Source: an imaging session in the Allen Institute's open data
# Made to fire together: motor cortex neurons mostly keep their old partners

In this session a mouse earned water with brain activity that it did not produce. A laser fired one of two groups of ten neurons in its motor cortex, and the resulting glow pulled a water spout to its mouth. Each group was made to fire together more than twenty times, and water usually followed within about a second. Joint firing followed by reward is the textbook recipe for binding neurons into an assembly.

No clear binding followed. The same twenty cells did, however, already contain small teams of their own. One trio pulsed together about once a second, flared with stray licks and fell quiet when the mouse drank. Yet firing one member of such a team did little or nothing to the others, which suggests that a shared input holds them together.

## The circuit and the experiment

Excitatory neurons in layer 2/3 of motor cortex receive input from other cortical areas and the thalamus. They excite one another sparsely, recruit local inhibitory cells, and feed the deeper layers that send commands out of the cortex. Two of them can therefore be active together because one drives the other, or because both listen to the same source. Watching cannot separate these cases, but firing one cell at a time can help.

The mouse was a seven-month-old female whose excitatory neurons carried two proteins. The calcium indicator GCaMP6m brightens when a cell fires, and the light-gated channel ChRmine lets a focused laser make it fire. Twenty cells chosen by the experimenter, about 125 micrometres deep in primary motor cortex, were imaged 16.5 times a second. Responses below are percentages of a cell's resting brightness.

The session had three parts. First came a five-minute map, in which the laser visited one cell every 0.64 seconds, 506 times in all. Then came nearly seven minutes of the task. Every 6 to 10 seconds the laser drove one group for a little over a second: group A 28 times and group B 21 times. Either group's fluorescence advanced the spout, and a lick on its arrival released water. About a minute after this pairing, the map was repeated with 504 stimulations.

All measurements come from this one session in one mouse. The signals include some glow from surrounding fibres, and neither cell positions nor body movements other than licks were available.

## Ten cells fire hard, and the other ten barely notice

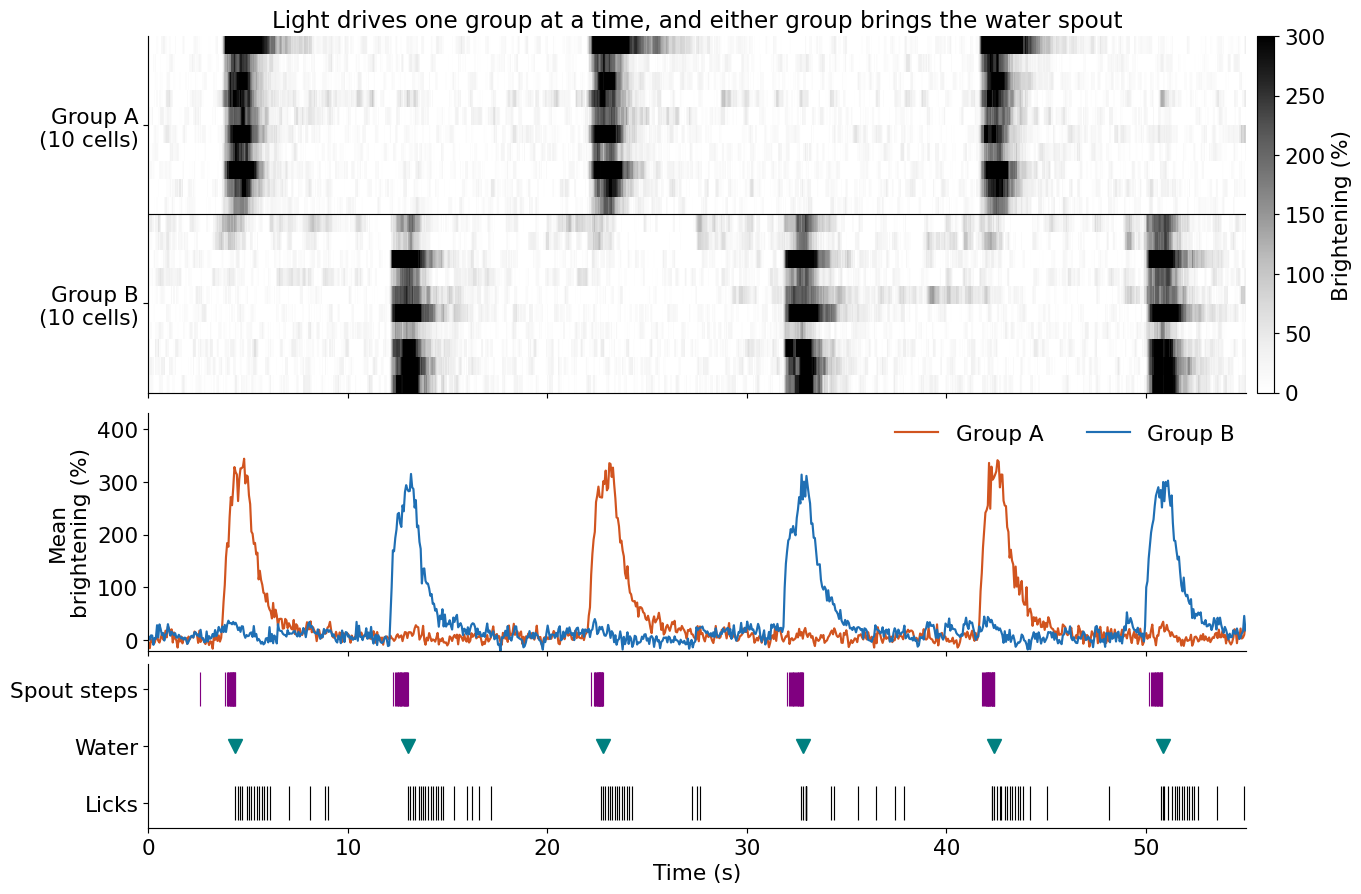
The figure shows about a minute of the task. Each dark block is one group answering the laser, followed by the spout's advance, water and a bout of licking.

The cells were very obedient. Stimulated alone, the median cell brightened by about 280%, peaked after 0.3 seconds and lost half of that signal in another half second. Stimulated in groups, cells brightened by more than 30% on 488 of 490 occasions. Apart from slow drift, a typical cell's response varied by only about 15% of its size from one activation to the next. A little of that variation was shared among group members (correlations of about 0.2), which could reflect either cortical state or the delivery of light.

This activity did not measurably spread to the other group. In the first 0.6 seconds, group A brightened by 173% while group B changed by 1.8%, give or take 3.4. When group B brightened by 142%, group A changed by 0.5%, give or take 2.7. No single cell in the unlit group responded reliably in that window.

The likely reason is that ten neurons supply a tiny share of any other neuron's input, and the inhibition they recruit offsets part of it. The groups may also have lain far apart. In visual cortex, ten-cell stimulation excites cells within about 30 micrometres and suppresses more distant ones by roughly 1% (Nature Neuroscience, 2024; PMC10774145). Suppression that small would have gone unseen here, as would any input too weak to change firing.

The laser did practically all the work of the task. Of 1,138 spout steps, 1,136 came during an activation or its afterglow, and 42 of 43 trials ended in water. The rewarded lick came a median of 0.09 seconds after the spout arrived, with no improvement after the opening trials. Trained mice can detect the firing of roughly 14 neurons in sensory cortex (eLife, 2020; PMC7695456), but nothing here shows that this mouse felt its ten. The approaching spout could have been cue enough.

## A few cells answer their neighbours, perhaps to stray light

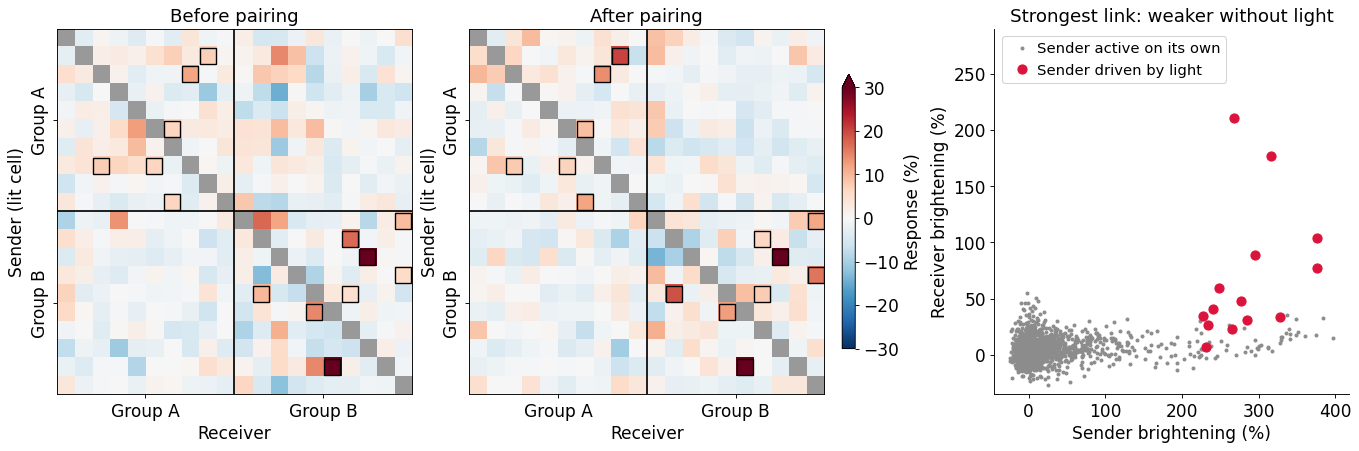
Each square in the two maps shows how one cell, the receiver, responded when another, the sender, was lit, compared with its response to other senders. Most show only noise. Across both maps, 14 of the 380 possible directions stood out from shuffled data, and these are outlined. Call them links. All were positive, with a median response of 11%. All lay within a group: 14 of 180 directions there, against none of 200 between groups.

That preference for group mates was present before any pairing. The simplest guess is that each group was a spatial cluster, so that group mates were also close neighbours. Close neighbours are more often connected, but they are also more likely to catch some of the laser or to overlap with the sender's glowing branches.

The two strongest links permit a test, because their senders sometimes fired without the laser. Both ran one way only, with responses of 55% and 38% in the first map. When light drove the sender, the receiver's signal was 13 to 23% as large as the sender's. When the sender was active on its own, that share was at most 6%. The right-hand panel shows the stronger pair: natural events as large as the evoked ones moved the receiver much less.

A synapse should work whatever made the sender fire, and so should a simple leak of fluorescence. These two links therefore probably arise from laser light reaching the receiver or its dendrites. The case is not closed, since large natural events were few and the laser may evoke tighter bursts of spikes. The weaker links gave no clear answer either way. Still, the 14 links should not be read as 14 synapses.

## Pairing leaves no clear mark on the map

The second map resembled the first, with a correlation of about 0.5 that came almost entirely from the links. No single direction changed by more than chance allows. The 14 links averaged 14.3% before pairing and 14.7% after.

That average hides opposite shifts. The strongest link lost over a third of its size, while the twelve weaker ones rose from about 9 to about 12%. This is a hint of strengthening, but only a hint: half of those links lay in group B, whose brightness was drifting, and the rise in group A's six, from 8% to 12%, was within noise.

If pairing had bound each group together, cells should have gained influence over group mates in particular. Their advantage over outsiders was 1.5 percentage points before and 2.5 after. That gain of 1.0 has a 95% interval from −0.2 to +2.1, so it is compatible with nothing, but also with a doubling of this small advantage. In group A the gain was only 0.4.

Ongoing activity showed no binding. Group mates were more correlated than outsiders by about 0.02, both before and after. Nor did the typical cell become easier to fire. Group A's median response to direct stimulation, relative to resting brightness, was 99% of its earlier value. Group B's fell, for reasons taken up below.

Other experiments have produced lasting change. Driving visual cortex neurons together 50 to 100 times can make them spontaneously coactive, and slice work attributes much of this to increased excitability (Alejandre-García and colleagues, 2022; PMC9197391). In motor cortex, mice that learn to drive a spout with their own neurons show altered influence between cells from one day to the next (2026 preprint; PMC12991118).

This session delivered fewer pairings and tested their effect within minutes. Strong direct stimulation may also have hidden a change in excitability. A further guess is that reward taught the circuit little because it arrived whatever the cortex did on its own. There was no error to correct.

## Natural partners show little sign of driving each other

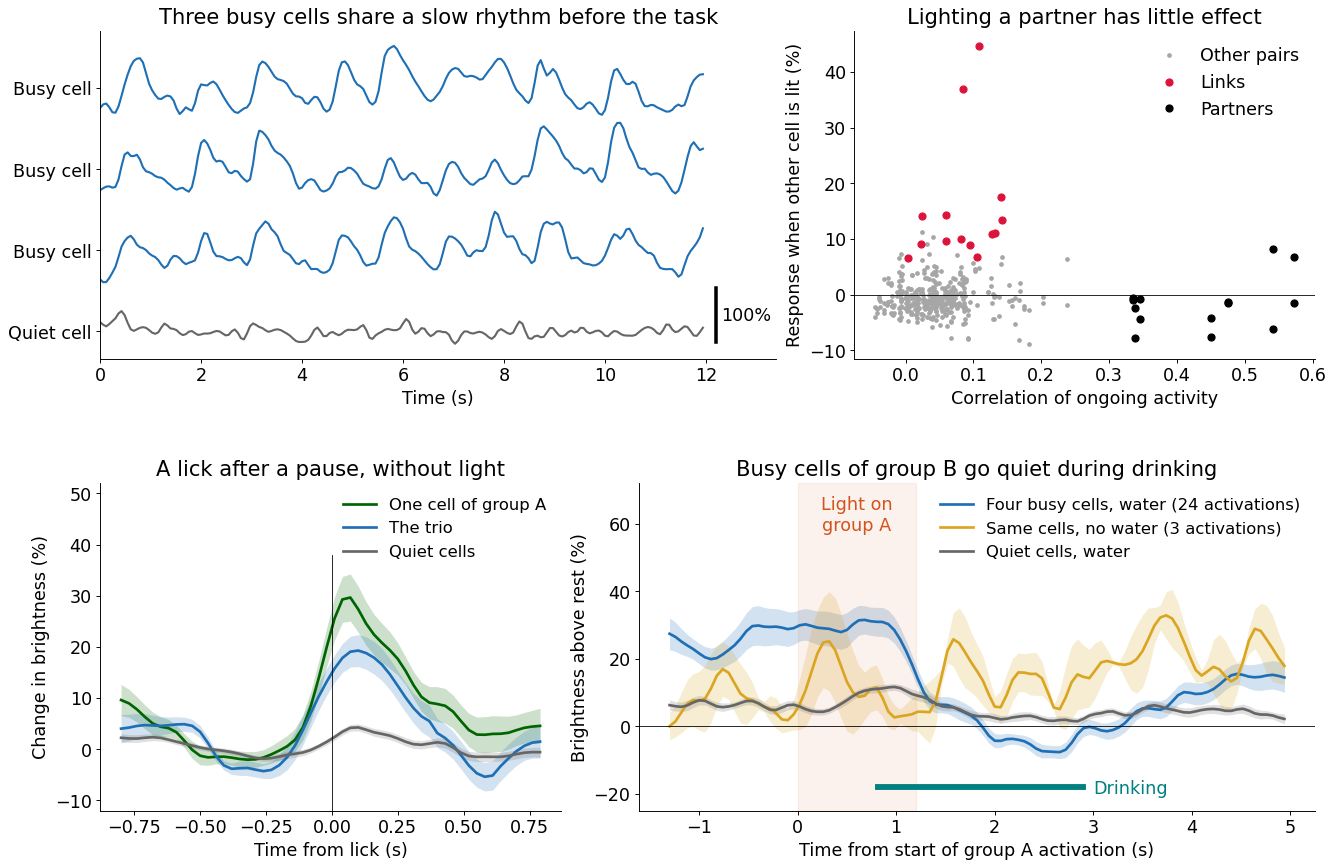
Between their own turns under the laser, the cells were very unequal. In the first map, five busy cells were active 20 to 26% of the time, two were active about 10% of the time, and thirteen quiet cells less than 5%. All five busy cells belonged to group B. These proportions describe a hand-picked sample.

Most pairs were nearly independent, with median correlations of 0.04 to 0.06 in the two maps. Seven of the 190 pairs stood apart, with correlations of 0.35 to 0.58. Call them partners. Three of these pairs crossed the boundary between the groups. Discounting the background glow shared with quiet cells barely changed the strongest correlations, and neither did discounting brain motion in the final map, where it was sampled about once a second. Partners were also not one cell counted twice, since each answered the laser separately.

The core was a trio of busy cells, shown at upper left in one of their clearest stretches. Before the task they rose and fell together at about 0.9 cycles per second. This rhythm was not locked to the laser, which visited cells 1.6 times a second. It was less distinct during the task and remained clear in only one cell afterwards. Even so, the trio's closest pair stayed correlated at 0.63, 0.49 and 0.53 across the three parts of the session. Six of the seven partnerships were evident in both maps; the other fell from 0.59 to 0.10.

Lighting one partner changed the other by −1.6% on average, with a standard error of 1.3 (upper right panel). That is far below the 11% of a typical link. Linked cells, for their part, had a median correlation of 0.09, only slightly above that of other pairs. Over all pairs, correlation said almost nothing about influence (rank correlation 0.05).

Partners therefore probably share an input, either from elsewhere in the brain or from many unrecorded neighbours. They may still be connected. No partner pair was a link, but both kinds are so rare that chance alone would keep them apart more often than not. Partners are also noisy receivers, typically needing a 16% response to stand out, so a link in any one pair could have been missed. The much larger motor cortex study cited above found that correlation does predict influence, though weakly, at about 0.09. Twenty cells could not resolve a relation that small.

## The trio and a fourth cell flare with stray licks

In the seconds after a drink, the mouse often paused and then touched the spout again, usually with a single lick. Four cells brightened sharply at these moments, away from any activation (lower left panel). One cell of group A rose by 27%, and the members of the trio by about 20%, 20% and 11%. Two other cells rose by 8 to 9%. The trio's rhythm may therefore follow a repeated movement, perhaps of the mouth, although licks were not recorded during the maps.

The signal reached half its height about when the tongue touched the spout, and was gone half a second later. Because calcium lags spikes, firing probably began as the tongue set out. There was no sign of a long preparatory ramp.

The group A cell and one member of the trio also answered other events. These two were the partners whose correlation had faded by the second map. They rose by 46% and 20% as the spout arrived with water. They also rose by about 25% at the start of a trial, when the spout withdrew and the rig gave its start cue, even when no lick was registered. The group A cell gave no such burst on the four activations of group B that brought no water, so it was probably following the mouse's situation and not the laser.

These two cells are thus not specific to tongue contact. They may report a brief postural adjustment or a jolt of arousal common to all three events. Brain movement is a less likely cause, since quiet cells changed little and sustained licking did not keep the pair bright, but it was not measured during the task.

## Drinking quiets the busy cells

After each reward the mouse licked about eight times a second for some two seconds. During that time four of the five busy cells dimmed, by 18 to 39%. They included the whole rhythmic trio. The typical quiet cell dimmed by only 3%. The dip appeared on 23 of 24 rewarded activations of group A, when these four cells were not themselves being lit (lower right panel).

At first sight this looks like one group inhibiting the other. The timing argues against that. The busy cells held steady through most of the stimulation, dropped after water arrived, and were lowest more than a second after the light had ended. At the end of the task the mouse stopped collecting water while the laser carried on. On those three activations of group A, the busy cells changed by −3%, +5% and +8%, compared with −29% when it drank.

Three late activations in a possibly sated mouse are a thin control, and the cells had less room to fall, starting 7% above rest instead of 26%. The lick-sensitive cell of group A also dipped, by 19% and on 16 of 17 rewarded activations of group B, but sometimes did so without water. Even so, drinking is the better explanation for the busy cells. It may withdraw the input that keeps them going, perhaps because the mouse holds the rest of its body still, or it may engage local inhibition. On this reading, the animal's own behaviour moved these cells far more than ten forcibly driven neurons did.

## One group fades, and the water comes later

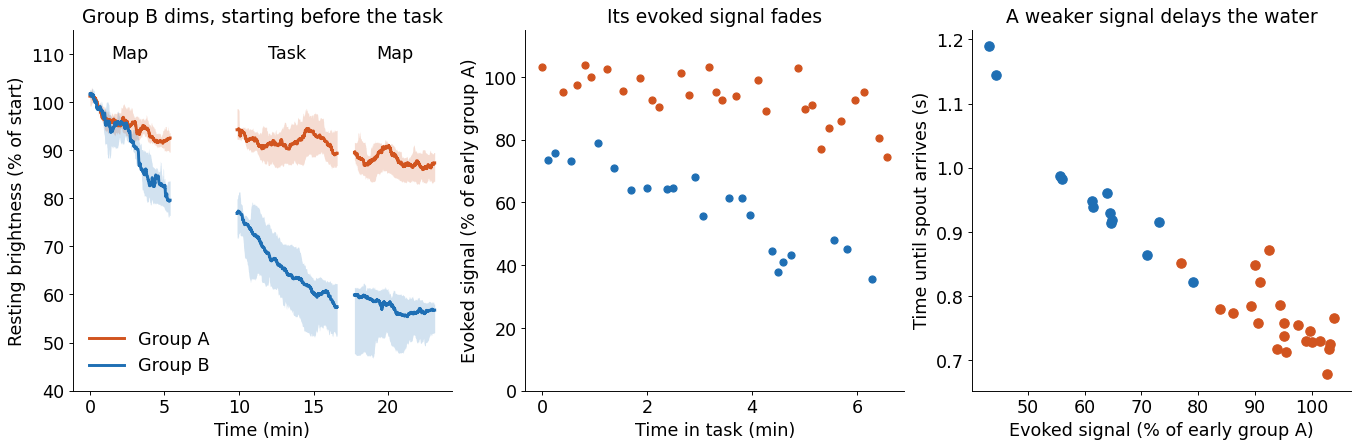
The largest lasting change in the session could easily be mistaken for plasticity. During the task, group B's evoked signal fell by 43%, while group A's fell by 14%. In the second map every group B cell gave less signal than in the first, with a median of 54%.

But group B was also dimming at rest, and this began before any pairing. Its resting brightness was 82% of the starting value by the end of the first map and 57% by the end of the session. Group A ended at 87%. Measured against their own resting brightness, group B's cells kept 76% of their response.

The likeliest cause is optical, such as a drift in focus or a partly obstructed light path over one part of the field. That would weaken both the imaging and the stimulation, and it fits the guess that the groups lay apart. Desensitisation of the light-gated channel may contribute, as shown for a related channel (Neurophotonics, 2026; PMC12831606). However, group A was driven more often and held up. The fading makes group A the cleaner test of pairing.

Because fluorescence drove the spout, the mouse bore the consequence. Across 35 comparable trials after the opening few, weaker signals brought the spout later (rank correlation −0.91). After group B fired, the wait grew from about 0.9 to about 1.2 seconds. The rewarded lick shifted almost one for one with the spout, as it largely must when licks count only on contact.

## What the session suggests

These upper-layer neurons could be fired almost without fail, yet each had little detectable hold on the others. Their natural coordination was confined to a few cells, several of which followed the starts and pauses of the animal's behaviour. Some two dozen joint activations per group, most of them rewarded, did not clearly redraw that arrangement. Whether more pairings, more time, or a reward that depended on the mouse's own effort would do so remains open.

